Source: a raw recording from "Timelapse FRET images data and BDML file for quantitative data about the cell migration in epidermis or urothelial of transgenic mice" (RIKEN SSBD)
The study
The authors use intravital two-photon imaging to compare cell movement in ear epidermis and bladder urothelium of anaesthetised adult mice expressing the ERK FRET sensor EKAREV. Tissue is unwounded, needle-wounded (skin) or laser-ablated (bladder); some wounded mice received the MEK inhibitor PD0325901 intravenously during imaging.

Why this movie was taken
It is one of several bladder recordings with a laser wound plus MEK inhibitor; a wounded bladder without drug was also filmed. The sensor is cytoplasmic (EKAREV-NES), so nuclei are dark. Grey is the CFP channel alone, not a ratio, so brightness does not report ERK activity. A square about 100 µm a side was ablated between frames 9 and 11 (48-60 min, inferred from the images). PD0325901 (5 mg/kg) was injected at an unknown frame, perhaps about 3 h after wounding (unconfirmed). 108 frames, 6 min apart, 0 to 643 min; 0.71 µm/pixel, 512 x 512 pixels. Each frame is one optical plane, apparently chosen from a z-stack; focus varies, so the layer in view and brightness can change for optical reasons. Frames are not aligned: whole-field jumps can be animal or stage motion. Lightly smoothed, fixed contrast, gamma 0.6.

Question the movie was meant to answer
How do urothelial cells around a laser wound behave over time when MEK is inhibited during imaging?

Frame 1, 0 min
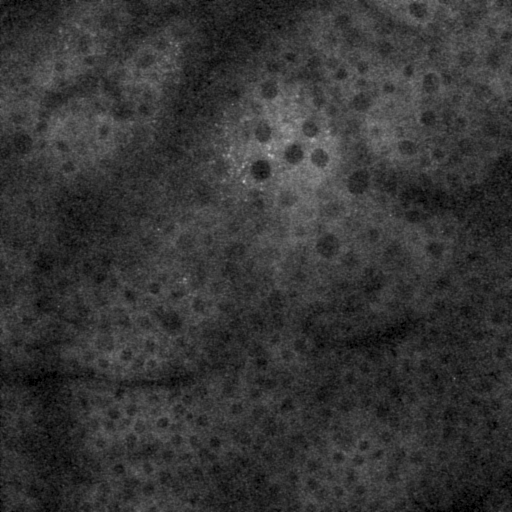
The bladder urothelium is a thin, stretchable barrier between urine and the bladder wall. From other work, small basal cells sit on the basement membrane, intermediate cells lie above them, and very large, often binucleate umbrella cells seal the lumen with tight junctions and uroplakin plaques. Adult urothelium is normally quiescent but regenerates fast after injury [PMC4915139]. In many epithelia, wounding raises EGFR-Ras-MEK-ERK signalling, which promotes cell migration. The experiment will kill a patch of cells nominally 100 µm wide and later block MEK, to test how much the surrounding cells' response depends on this pathway.

For now the epithelium is unwounded and continuous, with sensor-filled cytoplasm around excluded nuclei and no gap. Two nuclear size classes appear: a central group about 11-14 µm across, widely spaced and probably in umbrella cells, which are recognised by their large nuclei in bladders carrying this sensor [PMC5112504], and crowded nuclei of about 5-8 µm elsewhere, probably in basal or intermediate cells. Seeing both in one plane suggests that the mucosa undulates through it, and the dark furrows are probably folds. Bright puncta beside the large nuclei may be lysosomes or other vesicles. Cell borders are not resolved, so nuclei will be the main markers of movement; this single frame cannot show whether cells are moving.

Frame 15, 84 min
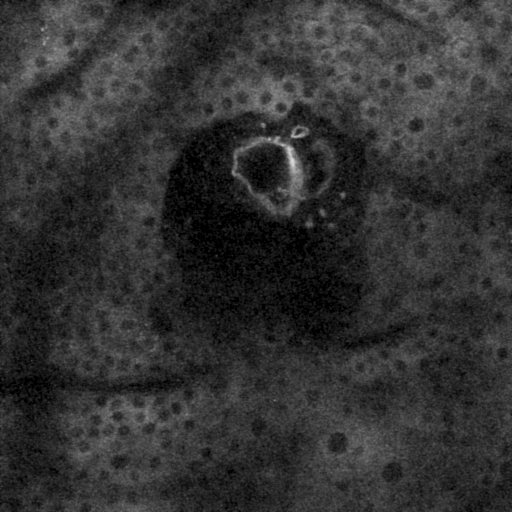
The laser has killed a patch of urothelium, and the tissue is in the damage phase rather than repairing. Until 42 min the central group of large nuclei kept its arrangement, so the cells were not exchanging places; the whole sheet spread evenly by about 3%, as stretching of the bladder wall would do. By 54 min that group is gone and the lost sensor leaves a dark hole, probably because membranes ruptured and cytoplasm leaked out. A round, bright-rimmed void about 50 µm across lies inside; it crumples by about 66-72 min and is probably a collapsing gas bubble or blister lined by heat-denatured, autofluorescent debris.

The hole is already about 135-150 µm wide at 54 min. Faint cells still present along its upper edge then have lost their signal by 72 min, and the hole grows by roughly 20% in area to about 140-150 µm in each direction. The surrounding nuclei spring outward by only about 1 µm meanwhile, so recoil explains little of this; delayed death of injured border cells or a focus change is more likely. From 72 to 84 min the margin barely moves, and distant large nuclei keep their spacing, so no closure is visible yet. If the drug came near 3 h, MEK is still uninhibited here.

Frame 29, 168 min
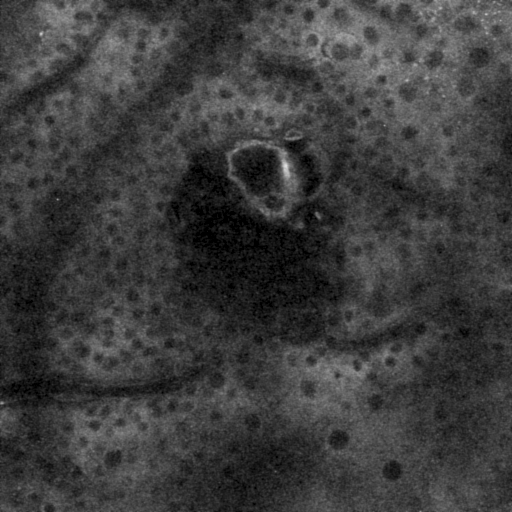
The urothelium has begun to close the wound as a broad, converging sheet. Surrounding nuclei start drifting inward at about 4-5 µm/h between 90 and 114 min, roughly 45-60 min after ablation, and reach 8-10 µm/h by 150-168 min. The margin itself visibly follows from about 114-126 min: living cells fill in the upper rim and the two flanks, and by 168 min cytoplasm with nuclei reaches the debris shell, while the lower margin changes little. The hole is now about 110-120 µm across.

Nuclei 75-110 µm from the wound centre move together while staying crowded, which points to collective sliding of a connected sheet. Those on the two flanks come about 23 µm closer to each other, those beyond the upper and lower edges about 12 µm. Opposite sides approaching each other cannot be stage drift, although focus has probably shifted slightly and may exaggerate the margin's advance in places.

The delay probably reflects wound signalling and cytoskeletal reorganisation. Crawling and actin-cable contraction cannot be separated here. If the drug came near 3 h, this is the pre-inhibition response; an undrugged wound in the same data set shows a similar lag and similar early speed.

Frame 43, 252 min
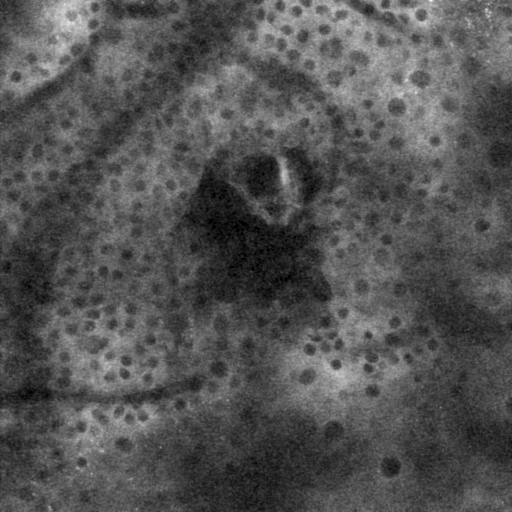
The urothelium converges on the wound at its fastest, and the whole visible sheet takes part. Nuclei on the two flanks come about 28 µm closer to each other and those beyond the upper and lower edges about 16 µm, again much more along one axis than the other. Until about 228 min the inward speed is 8-11 µm/h, and it is nearly the same about 75 and 130 µm from the wound centre, so cells far behind the edge move with it. This shared movement suggests that the connected sheet is pulled in from a distance, with nearby folds perhaps supplying slack and some general contraction of the bladder wall possibly adding to it. The hole shrinks from about 110-120 to about 95-105 µm across.

The lower side contributes least, its nuclei moving only about 5 µm. Its margin appears to jump inward by up to about 20 µm, mainly between 198 and 222 min, but nuclei sharpen over the same period, so a new focal plane probably exaggerates that step. Along the upper rim, cytoplasm now blurs the debris shell's edge; cells may be creeping against or over it.

If the drug came 3 h after wounding, near 235 min, most of this movement preceded it. Inward speed falls to about 6 µm/h between 228 and 252 min, but too few frames follow, and the gap is too much smaller, to tie that to the drug.

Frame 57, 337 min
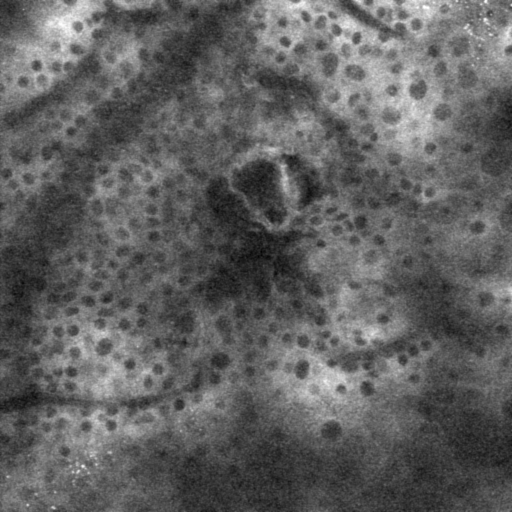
The urothelium keeps closing the wound, but the sheet around it now slides in more slowly. Inward speed of the surrounding nuclei settles from about 6 to 4-5 µm/h, and to about 3 µm/h after 324 min; flanks close by about 14 µm and the upper and lower sides by about 9 µm, roughly half of the preceding interval. The margin still advances. Cytoplasm with small, crowded nuclei, probably basal or intermediate cells, moves in some 12-15 µm from the flank beside the tip of the debris. Fainter cytoplasm encroaches about as far from the opposite flank, partly separating a small pocket beside the debris from a remnant about 75 by 45 µm below it. That haze may be thin cell fronts or out-of-focus tissue, since some deeper detail has also changed with focus.

Opposite sides still move toward each other, so drift cannot explain the convergence: the sheet is being drawn in from all sides, probably by border-cell crawling or contraction. As the gap shrinks, less tissue has to be drawn in, so slowing of the surrounding cells is expected even without a drug.

If the drug came near 235 min, closure outlasts dosing. The same dose blocked stretch-induced ERK activation in mouse urothelium when given 10 min beforehand [PMC5112504], so movement that does not need ERK is a plausible reading. Neither dosing time nor ERK activity can be read here.

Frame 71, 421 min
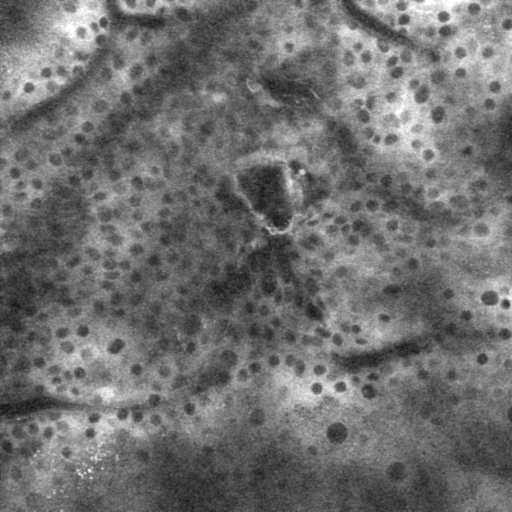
The urothelium has nearly covered the visible wound, filling the remnant below the debris that was still about 75 by 45 µm. Nuclei-bearing cytoplasm now extends up to the debris tip from below, leaving mainly a dim patch about 25-30 µm across on one flank. Small nuclei there line up in streaks, some elongated and pointing at the tip, as expected if cells stretch inward or the sheet puckers around a contracting point. They become distinct from about 379-391 min, when other nuclei also sharpen, so refocusing probably exaggerates this step.

The pockets beside the shell largely fill too, though the shell itself persists. Surrounding nuclei still converge, at a steady 2.5-3 µm/h until about 408 min. Cells nearest the wound move faster than those about 130 µm away, whereas earlier the whole sheet moved alike, so recruitment is now mostly local. Nuclei on the flank opposite the debris tip gain most, while large nuclei directly below barely gain on it.

If dosing was near 235 min, closure has continued for three hours, which favours a MEK-independent component. The sheet is slower than in the undrugged wound at the same age, where nuclei still move at about 8-11 µm/h, but that wound also has a much larger gap left to close, so the difference cannot be assigned to the drug.

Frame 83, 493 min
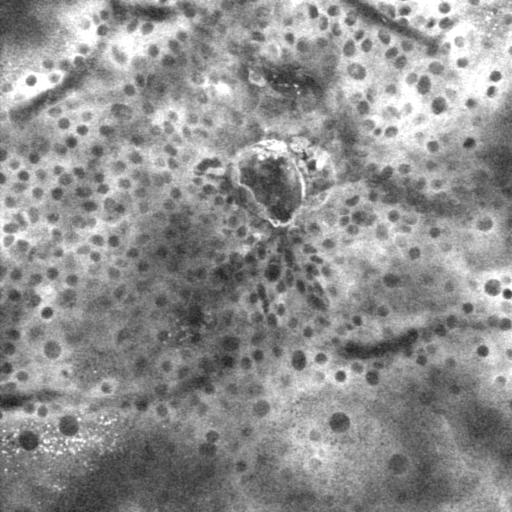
The urothelium has largely passed from closing the wound to holding a puckered, crowded closure beneath the dead shell. Below the debris tip, small, densely packed nuclei, many elongated, form rows that converge on the tip. This fan recurs from 433 min onward despite changing focus, strengthening the earlier puckering interpretation: cells probably stretched along their direction of travel, or were drawn together by contraction. The former dim patch beside the tip now contains nuclei too. Among the fan nuclei, a thin sensor-free streak becomes clear by about 463-469 min; it is some 25 µm long by 481 min and about 19 µm at 493 min. It could be a residual cleft between converging cells or part of an unlabelled cell.

New convergence is slight, mostly below 2 µm/h. Large nuclei below, the nearby fold and nuclei beyond the upper rim all shift about 5-8 µm the same way, and the debris tip about 5 µm, so most of this is whole-field drift.

The shell looks broader, with vesicle-like remnants and a thin arc beside it, but the focal plane may have exposed another part of it. Refocusing also explains the nuclei emerging across the neighbouring flank and two large, probably umbrella-cell, nuclei among puncta. Near-closure leaves little gap in which to judge MEK inhibition.

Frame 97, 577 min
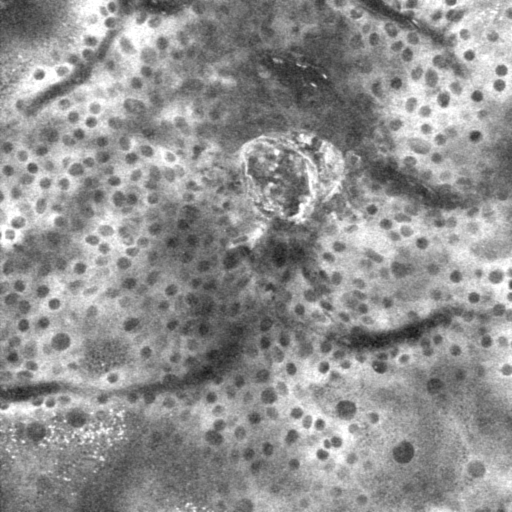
The urothelium remains closed around the dead shell, and what changes is mostly the shell itself. Round bodies about 4-5 µm across become more conspicuous inside it, especially from about 535-547 min, and the wall looks layered. They could be fragmenting debris or entering leukocytes; a progressive focus change could also reveal them, and the sensor cannot identify cell type. A bright strand below the shell, first faint near 535 min, is about 25-30 µm long by 577 min. It wraps around a small elongated dark nucleus, so it is more likely the sensor-filled cytoplasm of stretched cells under the shell than expelled material.

The nuclear fan below the tip persists but blurs and dims. Nuclei are still visible there, so this is more likely a depth change than reopening. The sensor-free streak among them shortens from about 19 to about 13 µm and becomes lobed, as a closing cleft or an unlabelled cell changing shape might.

Large nuclei below move about 10 µm and nuclei beyond the upper rim about 7 µm in the same direction, so drift dominates; opposite sides converge by at most some 5 µm. Small nuclei appearing among the large ones indicate a plane nearer the basal layers, not proliferation. With so little net closure left, this plateau cannot be attributed to MEK inhibition.

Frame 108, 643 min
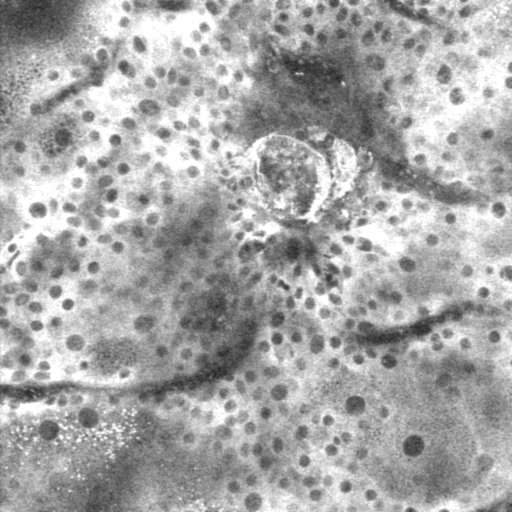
The urothelium ends the recording, nearly ten hours after ablation, still closed around a dead shell that it has neither cleared nor expelled. Large nuclei below, nuclei beyond the upper rim and the shell all shift about 7-10 µm the same way, so drift dominates; opposite sides converge by only about 2-3 µm.

Nuclei flanking the fan below the tip sharpen again, while its core stays dim with nuclei still visible in it; this supports the earlier view that the dimming was mainly a depth change, not reopening. The sensor-free body among these nuclei is still there but only about 10 µm long, one of a few small, dark, irregular bodies. A cleft that has nearly closed, a lobed leukocyte nucleus or a condensed nucleus of a dying cell could each look like this. The bright strand persists as cytoplasm around elongated nuclei, as expected for living cells beneath the shell.

On the neighbouring flank, a large nucleus ringed by sensor-free vesicles becomes clear, probably in an umbrella cell. It emerges gradually and sharpens with the whole tissue after 631 min, so refocusing explains it.

If dosing was near 235 min, substantial closure followed it, consistent with MEK-independent movement or incomplete inhibition. The undrugged wound of this data set was still visibly open at the same age, so inhibition clearly did not prevent repair here, but one wound each, with different shapes, cannot show whether it slowed it.

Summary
The urothelium is a layered barrier that can close a hole by moving neighbouring cells inward as a connected sheet. It was continuous at 0 min and held its arrangement until 42 min, stretching evenly by about 3%. Ablation left a hole about 135-150 µm wide by 54 min, which grew by roughly 20% in area as border cells died or focus shifted; recoil was only about 1 µm. Nuclei began to converge at 90-114 min, 45-60 min after ablation, and moved at 8-11 µm/h from about 150 to 228 min, almost as fast 130 µm from the wound centre as near the edge. The flanks approached each other about twice as far as the upper and lower sides (about 51 against 28 µm between 84 and 252 min). Speed then fell to about 6, 4-5 and 3 µm/h while the margin kept advancing. By 421 min most of the visible gap was filled, and by 493 min elongated nuclei converged below the dead shell. Little net convergence followed, and the shell remained at 643 min. Crawling and contractile pulling could not be separated, and focus changes exaggerated some steps.

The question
Partly. Surrounding cells paused for 45-60 min, moved inward collectively and nearly closed the visible wound; the frames at 168, 252, 337 and 421 min show this best, and 493-643 min show the plateau. If PD0325901 arrived near 235 min, the 337 and 421 min frames show substantial closure after it. The same dose abolished stretch-induced ERK activation in mouse urothelium [PMC5112504], so a MEK-independent component is plausible. Slowing is harder to judge. Sheet speed dropped at about 228 min, close to the presumed dose, and an undrugged wound of the same age moved faster (about 8-14 µm/h between 3 and 6 h). But the undrugged hole was still open, a shrinking gap needs less tissue, and another drug-treated wound slowed before 3 h. The injection time is unconfirmed and CFP alone gives no ERK readout, so the drug's effect on speed is not settled. A single plane cannot prove that every layer closed.

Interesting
1. Small nuclei form a fan converging below the shell (clear at 493 min, still recognisable at 643 min). Cells may stretch inward or pucker around a contractile point. Radially elongated nuclei also surround the undrugged wound, so the pattern does not need the drug. The pattern is fairly certain, its cause is not. Membrane and actin or myosin reporters, with laser cuts to test tension, could distinguish these.

2. Closure is lopsided: the flanks supply most of the movement and the lower side least, throughout rather than only early. Nearby folds might supply slack along one axis, or local damage might hold some cells back. Confidence is high for the asymmetry, low for the cause. Drift-corrected 3D tracking and repeated wounds at different distances from folds would test this.

3. Granular bodies appear in the persistent shell late on, and a sensor-free streak among the fan nuclei shortens from about 25 µm near 481 min to about 10 µm at 643 min while changing shape. The first could be leukocytes, fragmented debris or structures revealed by refocusing; the second a residual cleft closing, an unlabelled cell or a lobed nucleus. Confidence is low. Leukocyte reporters, death dyes and full z-stacks would identify them, and longer imaging would show whether the shell is expelled.

